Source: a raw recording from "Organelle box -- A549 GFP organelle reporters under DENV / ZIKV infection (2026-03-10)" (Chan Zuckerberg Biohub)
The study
Live A549 human lung adenocarcinoma cells, each well carrying one GFP-tagged organelle marker (NPM1, H2BC21, ACTB, SLC3A2 or G3BP1), are imaged in 3D every 6 h on a spinning-disk confocal. There are two uninfected wells, one Dengue-infected and one Zika-infected well per marker.

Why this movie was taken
It is one of 16 H2BC21 fields from the Zika well (D2), part of a collection for following organelles and cell shape during infection. Comparison fields are uninfected (A2, B2) and Dengue (C2). It was not chosen for what it shows and may be uneventful. Left panel: GFP-tagged H2BC21, a chromatin marker, as a maximum projection that may miss part of the cells' depth; gamma 0.7, fixed contrast, brightest parts can saturate. Right panel: label-free phase of the same field, one plane, reconstructed from brightfield. Scale 0.353 µm per pixel. Four frames, at 0, 6, 12 and 18 h after the first; filming began a few hours after virus was added, dose not given. No channel reports which cells are infected. Cells may move, divide or detach unseen between frames. Bleaching, drift and focus are uncorrected. Fields of one well may overlap and are not independent replicates.

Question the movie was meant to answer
Do the nuclei, their chromatin, and the number and shape of cells change over 18 h in the Zika-exposed well, and if so how, compared with uninfected wells?

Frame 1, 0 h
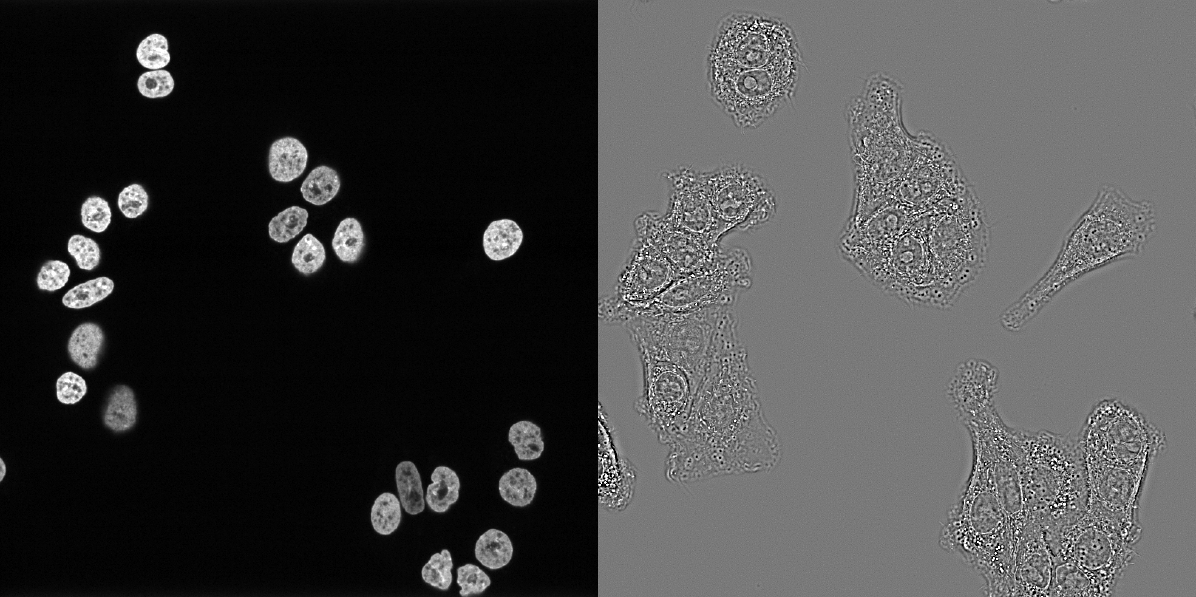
A549 cells are epithelial cells that grow as adherent islands, spread by lamellipodia and divide roughly once a day. Their tagged H2BC21, a histone H2B, is built into nucleosomes, so its signal maps chromatin: bright where DNA is compact, dark where nucleoli exclude it. Zika virus, by contrast, replicates in the cytoplasm on remodelled ER membranes, although in other infected cells its NS5 protein collects in the nucleus (PMC8699624). Nuclear effects could therefore be mostly indirect, through ER crowding that indents the nucleus, stress and interferon signalling, altered cycling or death, with a direct contribution from NS5 possible. The experiment asks whether such effects appear over 18 h.

At this first time point, a few hours after virus was added, the population looks like living interphase cells. About 25 nuclei lie in flat, attached islands, plus one elongated, probably migrating cell. Chromatin is finely mottled around clear nucleoli, with no mitotic figures and no shrunken, uniformly bright nuclei that would suggest apoptosis. Nuclei in the lower island include notched and lobed forms, but cancer lines often vary this way, so they are not evidence of infection. Nuclei also differ in brightness, which could reflect tag expression, DNA content or compaction; the dimmest, blurred ones may lie partly outside the imaged depth. Which cells are infected is unknown, so this is a baseline within the exposed well, not a pre-infection state.

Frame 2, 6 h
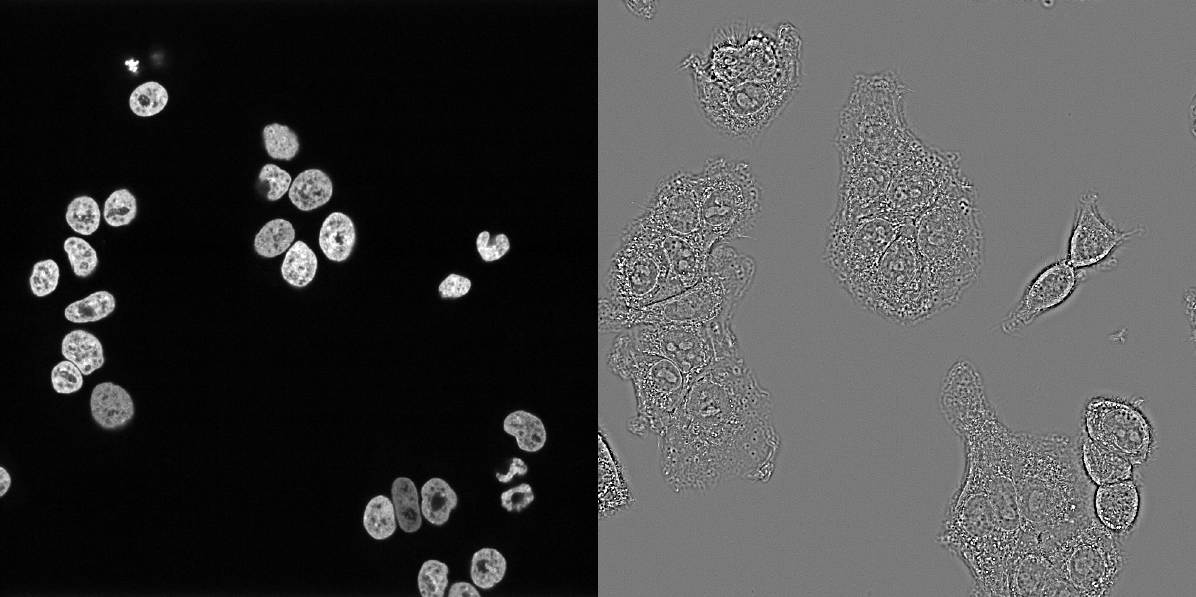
The population is still growing and cycling, and one cell is caught in the act of dividing. In the top group, one interphase nucleus has given way to a compact, intensely bright chromatin mass about 6 µm across, and its cell has drawn up into two rounded lobes with a notch between them and fine retraction fibres left on the substrate. A second, fainter chromatin mass lies blurred in the other lobe, probably above the imaged depth. Two condensed masses, one per lobe, fit late anaphase or telophase with the cleavage furrow closing; apoptotic collapse is much less likely. Its neighbour remains flat and in interphase.

Other divisions have already finished. The lone elongated cell is now two cells meeting at a narrow junction, with bright nuclei of roughly 106 and 86 µm² in place of one of 179 µm², one of them horseshoe-shaped. At the edge of the lower island, one nucleus has been replaced by two small, indented nuclei in compact, closely apposed cells, consistent with daughters still decondensing chromatin and respreading. The central island has gained a nucleus, probably through an unseen division of its uppermost cell.

Both blurred nuclei on the left now look sharp, supporting a depth effect, although one remains dim, perhaps from lower tag expression. Elsewhere chromatin shows no common shift, so exposure has not halted division across this field.

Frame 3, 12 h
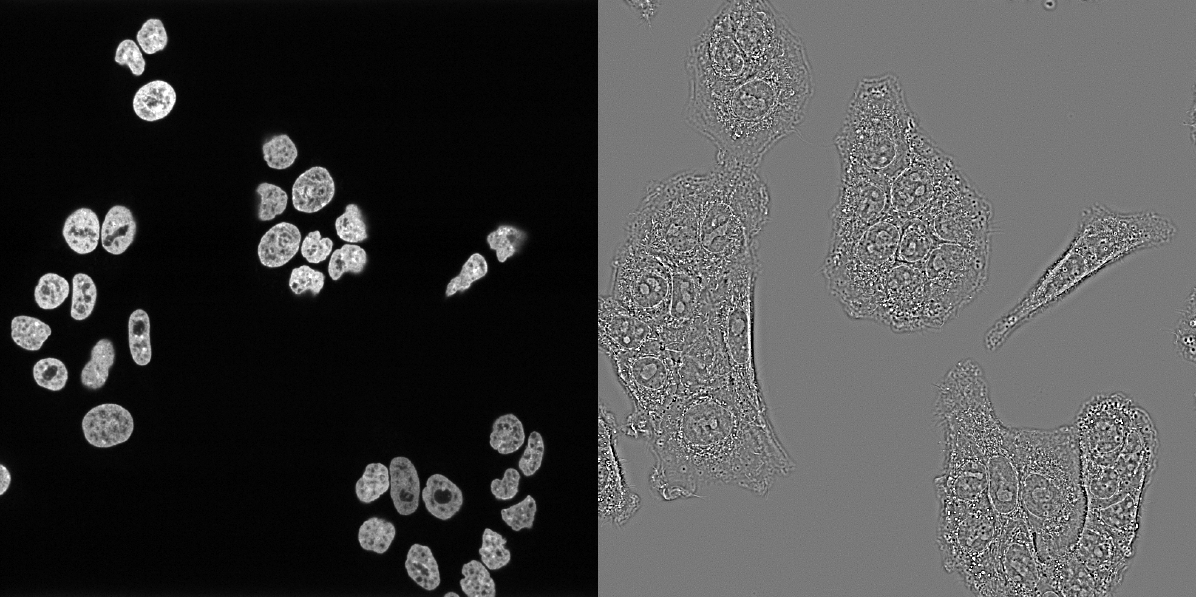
The population is proliferating quickly: nuclei rise from about 28 to 35, with no clear dying cell. In the top group, the dividing cell has finished cytokinesis: two small, intact nuclei with mottled chromatin now lie beside the larger neighbour in a flat, well-spread group of three cells.

In the central island, two large, bright nuclei are replaced by four small, lobed ones, the form expected when daughters rebuild their envelopes around incompletely merged chromosomes. The lower island gains about three nuclei, probably mostly through division. The two uppermost left-island nuclei have enlarged by about a quarter to a third, to near 185 µm², consistent with interphase growth, while their cells now touch the top group. The earlier migrating daughters have respread into a closely aligned, elongated pair, but their nuclei have become irregular and drawn out along the narrow cells rather than rounding up.

Small, indented nuclei cluster where division fits, and uninfected A549 islands in this experiment carry similarly lobed nuclei, so they need no viral explanation. Any infected cells remain unidentified.

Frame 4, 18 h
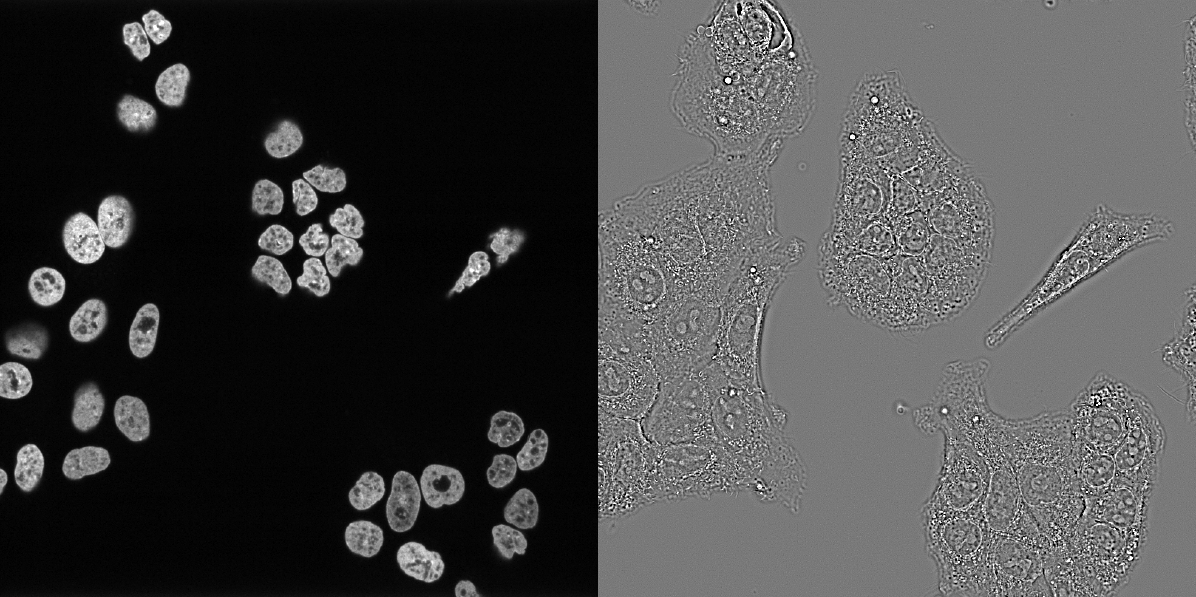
The cells keep dividing and closing the gaps between islands, and the nuclei show no change shared across this Zika-exposed field. Nuclei rise from about 35 to 39. In the central island, both large nuclei have been replaced by pairs of smaller ones, as expected if each cell grew through interphase and divided unseen. The bright nucleus of the top group and the large lower nucleus of the left island were probably replaced the same way. That left island has flattened and merged with cells entering at the field edge, so migration also adds nuclei, while the lower island seems to have lost one across the lower border.

In the top group, one of the small-nucleus cells is now flanked by sharply refractile, lens-shaped spaces, though its chromatin is not collapsed; it may be partly detaching, climbing, stressed or bordering fluid-filled gaps or vacuoles. Smooth refractile beads, about 2 to 3 µm wide, have also appeared on several cells in different islands. They have no visible chromatin signal and could be blebs, droplets or settled debris. The elongated pair's nuclei have crumpled further, perhaps squeezed by their narrow cells.

Over 18 h, nuclei rose from about 25 to 39 with no clear death. Four uninfected fields from the same experiment gained roughly 1.5- to 1.7-fold, so this 1.6-fold gain gives no sign of slowed growth. Without an infection marker, that could mean few infected cells or tolerated early infection.

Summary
A549 cells attach as epithelial islands, grow through interphase and divide, while the tagged histone H2BC21 follows their chromatin from condensed chromosomes back to mottled interphase nuclei. Zika replicates on ER membranes in the cytoplasm, so nuclear effects would be largely indirect, although viral NS5 can enter the nucleus (PMC8699624). At 0 h about 25 nuclei were all in interphase. By 6 h the lone elongated cell had become two daughters, two compact daughters sat at the edge of the lower island, and a top cell was dividing: it had two rounded lobes, each with a condensed chromatin mass, one blurred outside the imaged depth. By 12 h two intact nuclei occupied its place, the count was about 35 and the central island held eight. By 18 h the count was about 39, the central island had ten and the left island had flattened to meet its neighbours. Most divisions were inferred from replacement of nuclei, and migration across the field edge also changed the count.

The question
Partly. Across all four frames, this Zika-exposed field changed mainly by growth: nuclei rose from about 25 to 39 (roughly a 28 h doubling if migration is ignored), islands spread and most cells stayed flat. There was no clear death and no chromatin change shared by the whole field. Four uninfected fields from two wells behaved alike: nuclei rose about 1.5- to 1.7-fold against 1.6-fold here, chromatin unevenness was similar, the tag dimmed comparably, and strongly indented nuclei became commoner there too (roughly two to four in ten at 18 h, against three in ten here). No Zika effect is therefore detectable in this field. Infected cells are unmarked and few fields were compared, so a modest slowing or an effect in a few cells would be missed. In another A549 study, loss of cell attachment began only about 24 h after infection (PMC9431523), so these frames may also stop too early.

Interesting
First, some daughter nuclei stay lobed: the elongated pair is irregular at 12 and 18 h, and several central nuclei are lobed at both times. Uninfected islands also hold lobed nuclei from 6 to 18 h, so this is probably a trait of these crowded A549 cells, through squeezing or a weak lamina. Zika can make nuclei bean-shaped beside its ER compartment in astrocytoma cells (PMC8699624), so a contribution in single cells remains possible. I am confident of the persistence, not the cause. Stain lamin, viral envelope protein and microtubules.

Second, the central island doubles its nuclei from five to ten while its outline grows only about 40%, from roughly 3,000 to 4,200 µm², and pairs of its cells divide within the same intervals. This may reflect crowding and sister-cell synchrony. I am fairly sure of the counts, unsure of kinship. Track lineages every 10 minutes with a cell-cycle reporter.

Third, at 18 h refractile, lens-shaped spaces flank a top-group cell with an intact nucleus, and smooth 2 to 3 µm beads appear on several cells. The cell could be detaching, overlying a neighbour, being engulfed (entosis) or bordering large vacuoles, which Zika induces in neural progenitors (PMC9555206). The beads could be blebs, droplets or debris. My confidence is low. Membrane-labelled 3D stacks, viral staining and later frames would distinguish these.

